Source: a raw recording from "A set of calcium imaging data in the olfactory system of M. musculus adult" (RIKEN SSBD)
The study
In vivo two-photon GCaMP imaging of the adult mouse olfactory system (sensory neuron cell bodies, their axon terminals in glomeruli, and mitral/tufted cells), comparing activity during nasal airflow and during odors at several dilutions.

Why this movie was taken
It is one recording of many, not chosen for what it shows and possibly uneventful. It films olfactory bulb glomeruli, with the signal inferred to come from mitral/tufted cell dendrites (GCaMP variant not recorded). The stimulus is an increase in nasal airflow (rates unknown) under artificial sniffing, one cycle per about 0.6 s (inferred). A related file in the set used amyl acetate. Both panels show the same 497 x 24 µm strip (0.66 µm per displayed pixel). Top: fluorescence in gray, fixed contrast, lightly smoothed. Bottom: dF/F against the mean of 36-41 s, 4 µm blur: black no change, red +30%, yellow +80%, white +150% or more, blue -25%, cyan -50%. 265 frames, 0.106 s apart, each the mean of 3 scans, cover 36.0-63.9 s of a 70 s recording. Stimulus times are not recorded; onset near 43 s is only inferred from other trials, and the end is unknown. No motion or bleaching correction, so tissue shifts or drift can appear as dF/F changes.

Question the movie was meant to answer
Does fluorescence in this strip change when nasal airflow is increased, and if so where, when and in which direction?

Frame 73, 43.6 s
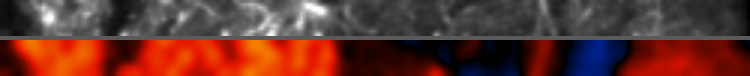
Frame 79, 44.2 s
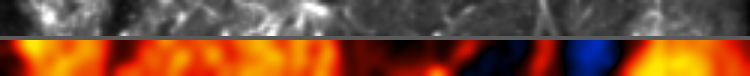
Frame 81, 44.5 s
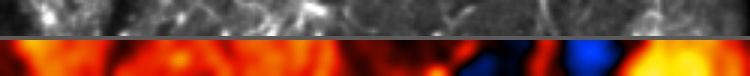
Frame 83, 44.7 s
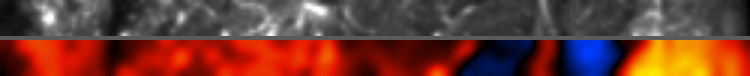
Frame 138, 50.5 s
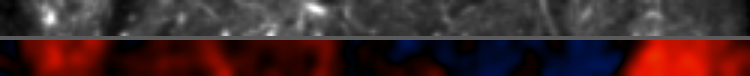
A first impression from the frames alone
Neighbouring territories show opposite airflow responses and opposite after-effects. Seen: while the third territory rises to about 70-80%, the adjoining patch loses its sniff peak at once and sinks 16-18%. Near 55.5 s the patch is released within one sniff and swings to about 13-19%, above its 11% baseline peaks, while the third territory falls to about 15% below its mean until the end. The border between them stays sharp. Known: glomeruli receive receptor-specific input, and suppressed tuft calcium usually accompanies reduced glutamate. Inference: adaptation around a new flow level would leave mirror-image after-effects: a reduced response where drive had increased and an enhanced one where drive had fallen. A second possibility is that the patch is driven at rest by trace odor or gentle flow and loses that drive when flow increases. Lateral inhibition remains possible, but the earlier notes report that an odor trial excited the third territory harder without lowering the patch.

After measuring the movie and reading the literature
Neighbouring smell-map patches react oppositely to airflow
In one recording of a mouse's first smell map, an apparent increase in nasal airflow brightened most areas but dimmed one patch and, more weakly, a second area; both recovered about when the flow seemed to end and then stayed slightly bright, while a smell that excited the neighbour more strongly dimmed the patch only late and weakly.

The tests that would settle the cause (input imaging, a flow trace, a repeat step, GABA block) cannot be run here. What follows is one airflow trial and one odor trial.

Seen. An apparent airflow increase at about 43.5 s brightens most of the strip. One rounded patch does the opposite: its sniff peaks fall below every baseline peak in 19 of 19 step cycles, then exceed every baseline peak in 11 of 12 cycles after release. Its cycle mean reaches -15%, recovers only partly, and swings to +7%, fading to +2-3%. The third territory climbs to 76%, settles near 20%, and ends at about -15%. Gray fluorescence agrees in sign and tissue shift is at most 0.13 px. The 4 um blur mixes signals across borders by a few pixels, but all six sub-blocks of the patch agree. Averaging three scans (0.106 s) limits timing, so 'within one sniff' is the finest statement. The dF/F reference is the first 5 s, so a drift could mimic a small rebound; a jump at release could not.

The pair is not special. A second region left of the process does the same more weakly (18 of 19, then 7 of 12), and distant A and B also undershoot.

Cause, untested. The third territory alone does not explain the sink: the patch falls as the third rises in the airflow trial (r -0.89), but odor drives the third past 100% while the patch first rises a few percent, where -20% was predicted. At release the patch is +13% while the third is still +8%. Reduced or retimed input is my favoured reading, at about even odds: the patch has the largest resting rhythm, its peaks come about 50 ms later in the step (A and B about 20 ms), and published MT suppression nearly always accompanies reduced glutamate.

Against it: 6 of 11 early-phase bins rise at onset, so phase does not decide direction. Late in the odor, patch peaks also sag below baseline in 11 of 19 cycles and rebound in 7 of 12. Inhibition from the wider airflow-driven population therefore stays a serious rival.

The after-effects are least secure. Adaptation gives the right signs, but the third barely relaxes and undershoots less after a larger odor response. Flow reset below its starting level would look similar, although odor also left territory A depressed.

Nearest opened paper: PMC3027679, where rat units change in mixed directions with clean-air flow. New here is the adjacent opposite pair with after-effects, once. The probable source paper could not be opened and may plot it.

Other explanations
1. Inhibition from other airflow-driven glomeruli, in or out of view (about 35%). For: suppression scales with excitation across MT glomeruli (PMC11908152); B correlates at -0.91; B carries -0.41 in a collinear joint fit; weak late sag in odor, 11 of 19 peaks. Against: B rose to 59% at odor onset without an early sink. Not excluded.

2. Inhibition from the third territory alone (about 7%). For: r -0.89 in the airflow trial, and the late odor sag. Against: in odor r is +0.92, the predicted -20% was not seen, and the release leads.

3. Flow reset below its starting level, or a changed inhalation waveform, as the source of the after-effects only (about 40%). For: sustained undershoots; sniff amplitude falls in A (7.1 to 4.4) and B (3.9 to 2.9) while the patch's rises. Against: patch phase stays on the late side. Odor also leaves A at -21 to -24%, so after-effects do not need a flow step. No flow trace exists.

4. Trace odor at rest, diluted by faster flow (a sub-case of the best reading, about 15%). Untestable here.

5. Motion, focus, bleaching, crosstalk or blood absorption (under 5%). Shift at most 0.13 px; change within one sniff; opposite signs in adjacent areas; brighter neighbours in odor do not darken the patch at onset.

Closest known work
Nearest: PMC3027679 (opened). Rat M/T units under deodorized low, basal and high nasal flow. Same: without odor, raising flow changed 55.6% of spontaneous patterns with no common direction and no significant mean-rate change. Differs: spikes of single units, no glomerular map, no after-effects in the passages read.

PMC8059884 (passages): MT-tuft glutamate and calcium; suppression, including glutamate decreases on inhalation attributed to likely clean air. Differs: no flow step.

PMC6597857 (passages): cells suppressed by clean-air inhalation (21 of 231 sTCs, 2 of 89 MCs). Differs: single cells, no flow change.

PMC11908152 (passages): suppressed MT glomeruli scale with excited ones. Differs: odor concentration.

PMC13116878 (passages): glomerulus-specific basal activity partly driven by airflow. Differs: basal maps.

PMC4585128 (passages): habituation attributed to the periphery. Differs: odor.

What is left as new: opposite responses of adjacent territories to one flow step, each followed by an opposite after-effect, in one trial.

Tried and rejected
- The third territory as sole inhibitor: fitted in the airflow trial, wrong prediction in odor.
- Early sniff phase as a sufficient predictor: fails in 6 of 11 bins at onset.
- Odor as a clean negative control: weakened by late suppression, 11 of 19 peaks.
- Motion: at most 0.13 px, with a 1 px test shift recovered as 0.98.
- Display scaling: same signs in gray. No repeated frames; 0.04% of gray pixels saturated.
- Edge effect: all six sub-blocks of the patch sink 8-15% and rebound 3.6-5.9%.
- Strict mirror symmetry: not supported in size, time course or phase.
- Joint regression (R2 0.73): collinear, not used to name a source.

